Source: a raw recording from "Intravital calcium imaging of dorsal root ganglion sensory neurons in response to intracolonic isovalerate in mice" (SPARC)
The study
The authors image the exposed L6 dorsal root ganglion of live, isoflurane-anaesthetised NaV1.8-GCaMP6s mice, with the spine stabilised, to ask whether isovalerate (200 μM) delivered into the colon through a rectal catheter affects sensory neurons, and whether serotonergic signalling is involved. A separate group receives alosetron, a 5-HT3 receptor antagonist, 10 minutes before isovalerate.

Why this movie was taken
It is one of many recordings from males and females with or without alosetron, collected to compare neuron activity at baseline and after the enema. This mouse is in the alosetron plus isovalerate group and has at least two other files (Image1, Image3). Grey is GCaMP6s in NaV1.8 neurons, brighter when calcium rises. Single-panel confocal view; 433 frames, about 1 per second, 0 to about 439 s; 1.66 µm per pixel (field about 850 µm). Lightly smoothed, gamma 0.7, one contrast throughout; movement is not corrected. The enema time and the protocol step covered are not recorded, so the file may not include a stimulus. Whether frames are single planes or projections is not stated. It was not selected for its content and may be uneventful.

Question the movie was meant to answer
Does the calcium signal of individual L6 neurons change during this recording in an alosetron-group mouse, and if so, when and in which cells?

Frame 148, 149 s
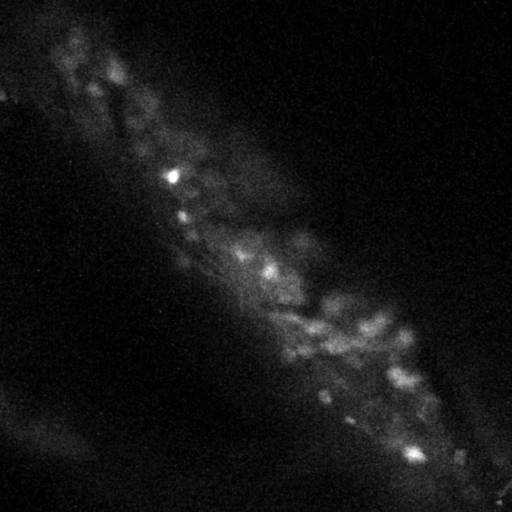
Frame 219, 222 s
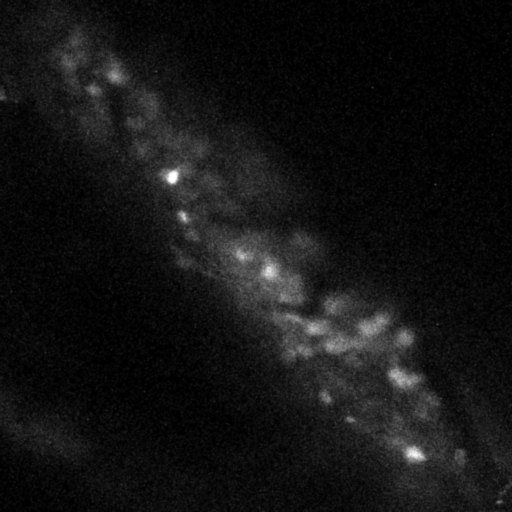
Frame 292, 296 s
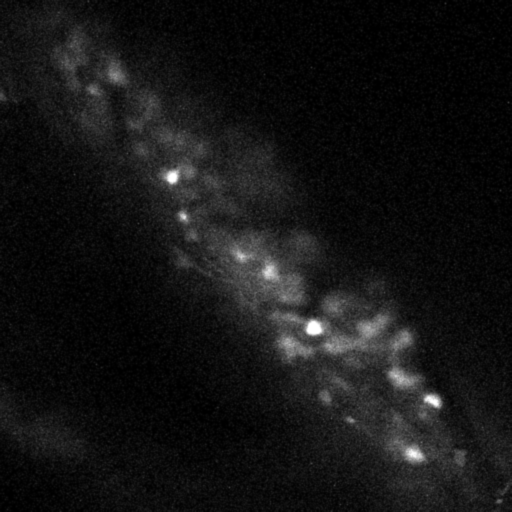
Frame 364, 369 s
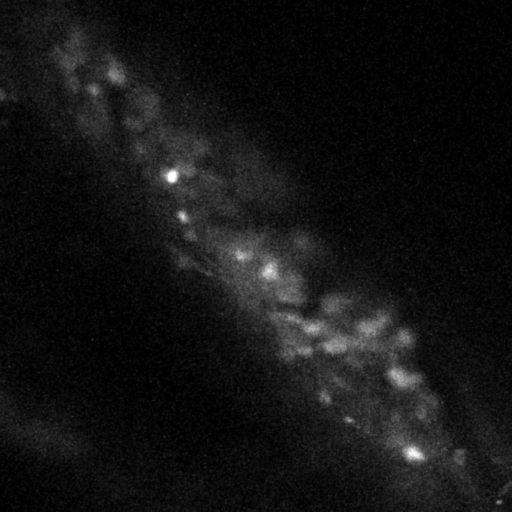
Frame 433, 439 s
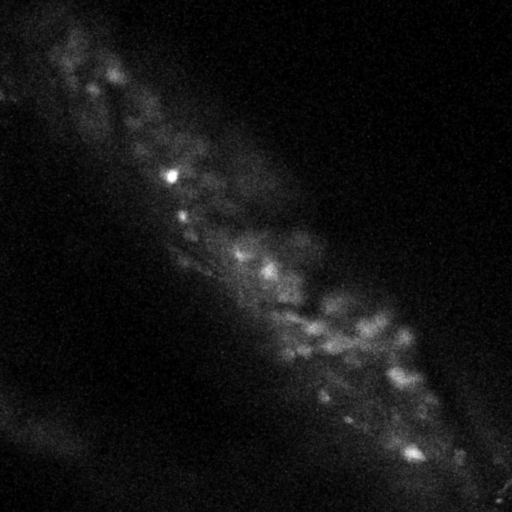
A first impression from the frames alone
An early-recruited neuron switches off as the wider group peaks. The frames show the burster on from about 275 s. The outer-edge neuron is near-saturated at 296 s and much dimmer at 301 s, when the soma below the burster, the elongated somata and several dim cells are raised. The notes put the outer-edge cell at half by about 300 s, the group peak at about 300-304 s, and a late upper-end cell near 317 s. A simple pressure ramp crossing fixed thresholds predicts that cells recruited early stay on until the drive falls. The burster fits that (first on, among the last off) but the outer-edge cell does not. Inference: the event is a sequence of overlapping cells. It could reflect rapidly and slowly adapting afferents sharing one stimulus, a contraction moving through an organ, or several linked inputs. This revises the threshold-ramp reading in the notes.

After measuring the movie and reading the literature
Some sensory neurons finish before others start
During one group event in a living mouse ganglion, a bright edge neuron and several others fired for a few seconds and faded while further neurons were switching on and one stayed active throughout, so the neurons did not simply rise and fall together.

What could not be tested comes first: no pressure, motility or stimulus record exists, and the outer-edge neuron could not be followed into this mouse's other files. The cause is therefore open. The handover also failed to exceed chance in all five other movies.

What is seen is one event. At about 290-300 s, group firing sweeps through a ganglion that is otherwise mostly quiet apart from a bursting neuron. The outer-edge neuron rises at 290 s, peaks near 293 s and is at half height by 299 s; the burster lasts from about 275 to 307 s, and 18 of the 25 other responding regions are above half, or have yet to rise, after the outer-edge cell has faded. Clipping ends before the fade completes, the unclipped rim fades too, and 17 of 18 steady patches hold their brightness. Deconvolution ends its inferred firing at frames 292-294, while several later cells still show input at 295-300.

The neuron is not exceptional. Eight of 26 regions, including it, come on before frame 289 and are off before 296; ten come on at 291-300. Of 80 early-late pairs, 37 do not overlap, and 7 of 18 with the strictest regions. The outer-edge cell itself overlaps most late cells, finishing before only 2 of 10. I first read the onsets as separate volleys, but a single spread of onsets is not rejected (p = 0.48 and 0.18), so that claim is withdrawn.

One shared rise and fall across fixed thresholds produced no handover in any simulation, so the reader's rejection of that ramp holds for this event. Two pulses of drive, or one ramp with mixed adaptation, both gave values near the data. Mixed adaptation fits the outer-edge cell, brief in 2 of 2 long bursts, yet it was silent in all 11 shorter ones. A changing drive fits the double-peaked cells. I give these about 0.4 and 0.35, with the changing drive slightly ahead; the data do not decide between them.

Group events as such are common: co-activity exceeds the shuffled 95% level in four of five other movies. Order within them repeated in one mouse and not in another. No inference about isovalerate, alosetron, sex or organ is justified.

Nearest known work is optical sorting of colorectal afferents in ex vivo L6 ganglia, with reviews documenting brief, sustained and rapidly adapting types. What is left is a single in vivo example with no recorded stimulus. The record does not report it. It is real but of limited interest. Simultaneous colon and bladder pressure with imposed distension would decide between the readings.

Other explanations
1. Mixed rapidly and slowly adapting afferents sharing one stimulus, about 0.35. Simulated ramp plus adaptation gave rho 0.35 [-0.17 to 0.73] with handover in 88% of runs, so the data do not separate it from the best explanation. For: the outer-edge cell is brief while the burster is sustained in 2 of 2 long bursts. Against: it responded in 0 of 11 shorter bursts, which needs an added high threshold; several ROIs are double-peaked.
2. Body movement or somatic input, about 0.13: no regional displacement seen, but a distant twitch would not show.
3. Intraganglionic or vascular clustered firing, about 0.07: responders span the ganglion and this is not a nerve-injury model.
4. Chance coincidence: under 0.03 for the main event, but order within it may be ordinary scatter, as in the other movies.
5. Focus, saturation, bleaching or indicator decay as the cause of the outer-edge fade: under 0.03.
6. Depolarisation block or spike failure: cannot be tested with calcium alone.

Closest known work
Nearest opened: PMC6513768 (passages). Mouse L5-S1 ganglia imaged with GCaMP6f ex vivo, colorectal afferents sorted into four classes by imposed distension and flow. Same: ganglion, optical method, differing responses of afferents. Differs: ex vivo, known stimuli, no handover in the passages read. Left as new: one in vivo example with no recorded stimulus.
PMC6288476 (opened, passages): review; mucosal afferents give brief bursts, muscular ones respond to contraction, mesenteric ones are often rapidly adapting but are splanchnic. Same: diversity; differs: no simultaneous in vivo population in the passages read.
PMC12140901 (opened, passages): clustered in vivo firing of adjacent DRG neurons after nerve injury, linked to vessel movement. Same: co-active cells; differs: injury model and adjacent cells.
PMC11017743 (opened, passages): in vivo GCaMP6s spontaneous activity in L4; no population sequence in passages read.
PMC3791392 (opened, passages): stretch-evoked firing of colonic afferent endings with muscle paralysed.
PMC7991386 (opened): optical visceral DRG recording; search words matched only references.

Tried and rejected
Went against my first reading: distinct volleys (unimodal onsets not rejected, p = 0.48 and 0.18); strict handover by the outer-edge cell (2 of 10 late ROIs); repeat of the handover in other movies (0 of 5 beyond chance); spatial order (0.17 strict); onset-offset rho not significant in the strict set. Firing order across two events differed: rho -0.11 (n=20), 0.80 (n=9), 0.50 (n=9), with windows picked by eye.
Position along the ganglion did not separate the sets (p = 0.54).
Ruled out for the fade: focus, drift, clipping, duplicated frames, slow indicator decay.
Processing: the copy is smoothed, 8-bit, gamma-coded and clipped; my traces use a 3-frame mean, which blurs times by about 1 s. Whether frames are projections is not stated; a projection could merge cells in depth but would not create differences of several seconds. The excerpt is the whole file. The first main-movie synchrony test chose ROIs inside the event; it was redone with ROIs from outside.

